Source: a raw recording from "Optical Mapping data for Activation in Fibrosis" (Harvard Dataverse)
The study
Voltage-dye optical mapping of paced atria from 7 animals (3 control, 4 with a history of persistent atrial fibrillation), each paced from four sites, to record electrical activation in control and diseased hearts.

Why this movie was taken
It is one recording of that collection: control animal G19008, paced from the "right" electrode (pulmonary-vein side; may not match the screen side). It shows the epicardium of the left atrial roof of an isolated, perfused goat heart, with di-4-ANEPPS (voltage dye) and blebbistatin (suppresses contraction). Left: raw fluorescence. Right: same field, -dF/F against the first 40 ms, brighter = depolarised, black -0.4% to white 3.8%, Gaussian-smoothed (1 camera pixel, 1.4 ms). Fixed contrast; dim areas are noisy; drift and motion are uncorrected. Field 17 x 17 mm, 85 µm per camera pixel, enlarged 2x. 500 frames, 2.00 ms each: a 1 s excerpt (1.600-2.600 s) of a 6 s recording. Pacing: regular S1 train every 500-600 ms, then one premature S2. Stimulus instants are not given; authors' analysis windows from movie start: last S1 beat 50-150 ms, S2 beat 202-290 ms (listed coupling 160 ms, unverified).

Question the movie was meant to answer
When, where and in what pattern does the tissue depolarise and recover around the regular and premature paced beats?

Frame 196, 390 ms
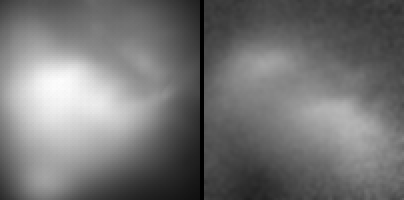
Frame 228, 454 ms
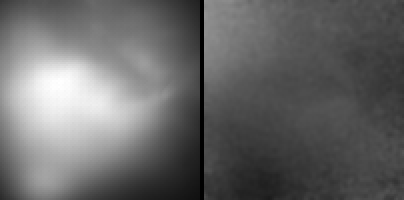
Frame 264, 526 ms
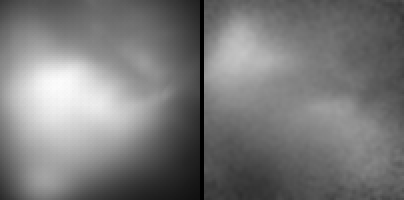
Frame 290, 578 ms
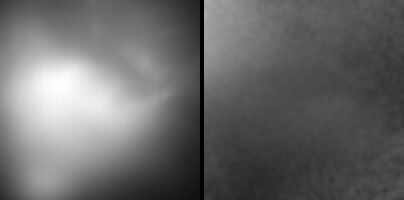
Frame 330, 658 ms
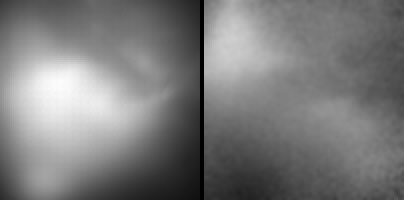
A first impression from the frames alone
Five further rapid waves follow the presumed S2 in a control atrium. Seen: after the second wave the lower right fires again at about 377, 494, 621, 778 and 937 ms, and the roof is still recovering from the last wave when the excerpt ends. Background: the protocol lists one premature S2, which does not explain these waves. My notes record two other control hearts as quiet for more than 600 ms after S2. Inference: S2 may have induced a tachyarrhythmia, by re-entry outside the field or a rapid focus. Undocumented burst stimulation is the main alternative. If the waves are not paced, a recording labelled control S2 includes induced arrhythmia, which matters for the control versus AF comparison.

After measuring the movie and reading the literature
Control goat atrium keeps firing after premature beat
In a recording of a healthy goat atrium meant to show one regular and one early paced beat, five more waves follow at irregular 118-160 ms intervals, most likely a fast abnormal rhythm although hidden rapid pacing cannot be ruled out, and the apparent early beat itself comes about 20 ms too soon for its listed timing.

What cannot be tested comes first. There is no stimulus record and only 1 s of a 6 s recording, so whether the extra waves were paced is inferred.

This control movie should show one regular and one premature beat. It shows seven waves. After the presumed S2 at 234 ms the roof depolarises again at 378, 496, 622, 778 and 938 ms, and is still recovering at the end. All five are real: they propagate, appear in raw fluorescence and are not image shift or repeated frames. Before wave 1 the tissue was at rest; before every later wave it was still repolarising. None of five other movies, two of them controls, shows such a run, though one AF-history heart has weaker irregular activity.

For an unpaced rhythm: intervals range from 118 to 160 ms and no one-to-one train tried fits. One of the five later waves begins at a second site, leading by about 7 ms in smoothed and raw data. The protocol has no bursts and says that S2 sometimes caused AF. Against it: the other four start where the regular beat starts, and the seven times lie near multiples of 20 ms, as a 50 Hz burst with partial capture would give. That fit is nominal (p = 0.02) and vanishes when other periods are scanned (p = 0.41), but it keeps burst pacing open. I give unpaced tachyarrhythmia 75%.

Mechanism is untested. The field is silent for 84-120 ms of each cycle, so a complete surface circuit inside it is unlikely. A focus, a small circuit near the electrode, or re-entry below or outside the field all remain.

The presumed S2 is also odd. It follows S1 by 136-144 ms across the field, against a listed 160 ms. Of four comparison hearts measured the same way, three match their listed value within 8 ms at the median and one is much longer; only G19008 is shorter. Either the label is wrong, the clock is wrong, or this beat was not the programmed one. Its normal origin favours a label error.

The nearest paper is the inferred source, PMC8496790. It excluded a right-site beat in an AF-history animal for wrong origin and too short an interval, but counts all control recordings and does not report this run. Inducible AF in normal goats is known. What is new is small: a data-quality note on at most one of 12 control S2 recordings.

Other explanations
1. Undocumented pacing, about 20%. (a) One-to-one pacing: disfavoured by unsteady intervals. (b) Rapid burst, for example 50 Hz, capturing one stimulus in 6-8: fits the constant onset site in 6 of 7 waves and the nominal 20 ms lattice; does not readily explain wave 7's second onset, and Methods mention 50 Hz only for making the AF model in living goats. Not excluded.
2. Image artefact, under 2%: propagating upstrokes, agreement with raw signal, shift 0.06 pixel or less, no repeated frames.
3. Spontaneous sinus or ordinary atrial rhythm, about 3%: 375-510 per min is far above the 500-600 ms paced rhythm (inference).

What wave 2 is: (a) the S2 at a real coupling near 140 ms, listed wrongly, about 55%. For: same onset site; G19013 shows that listed values can disagree. (b) not the programmed S2, about 30%. For: too early for 160 ms. Against: same onset site as S1. (c) wrong frame time in this file, about 15%. Needs 2.3 ms frames; the other 500 Hz file, G19009, fits (260 for 260), but G19008's own clock cannot be checked.

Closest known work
Nearest, opened: PMC8496790. Same: S2-induced AF acknowledged, and a right-site beat earlier than programmed read as AF onset. Differs: AF-history animal, beat from the top, excluded. Left as new: one such run, and one too-short S2 interval, in one control recording.
PMC13743581 (opened, passages): wild-type goats have inducible AF, mean 9 s. Differs: in vivo, 10 s bursts, no optical mapping.
PMC10939464 (opened, passages): local trapped re-entry can appear focal. Differs: rat monolayers and models.
PMC4729779 (Angel 2015): could not be opened.
PMC11584087 (abstract only): breakthrough in a bilayer left atrial model.

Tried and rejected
One-to-one pacing at 100-170 ms in 10 ms steps: no steady latency. 50 Hz sub-multiple capture: nominally fits, not significant after a period scan, so left open. Run already under way just before wave 1: rejected, trace flat. Motion, duplicates, saturation: negligible.
Measurements against the reading: onset shared with S1 in 4 of 5 later waves; 20 ms lattice; listed couplings are not always reliable (G19013 gives 273-287 ms for 200); G19004 also has repeated activity; the site counter reached 8-10 events at some sites of G19011 and G19013 although medians were 2. Wave 7's second site lies in a dimmer area, though well above noise.
Projection, averaging or excerpting: the display subtracts a 40 ms baseline and smooths by 1 pixel and 1.4 ms, which cannot create waves; raw fluorescence shows them. One surface image sums light over depth, so a buried circuit could look focal. The 1 s excerpt hides the S1 train and the end of the run, so wave 1 as last S1 rests on the authors' window.
A check has a placeholder line of zeros, not used; earliest-pixel sites in a check are noise-prone, not used. Literature searches gave no direct match.

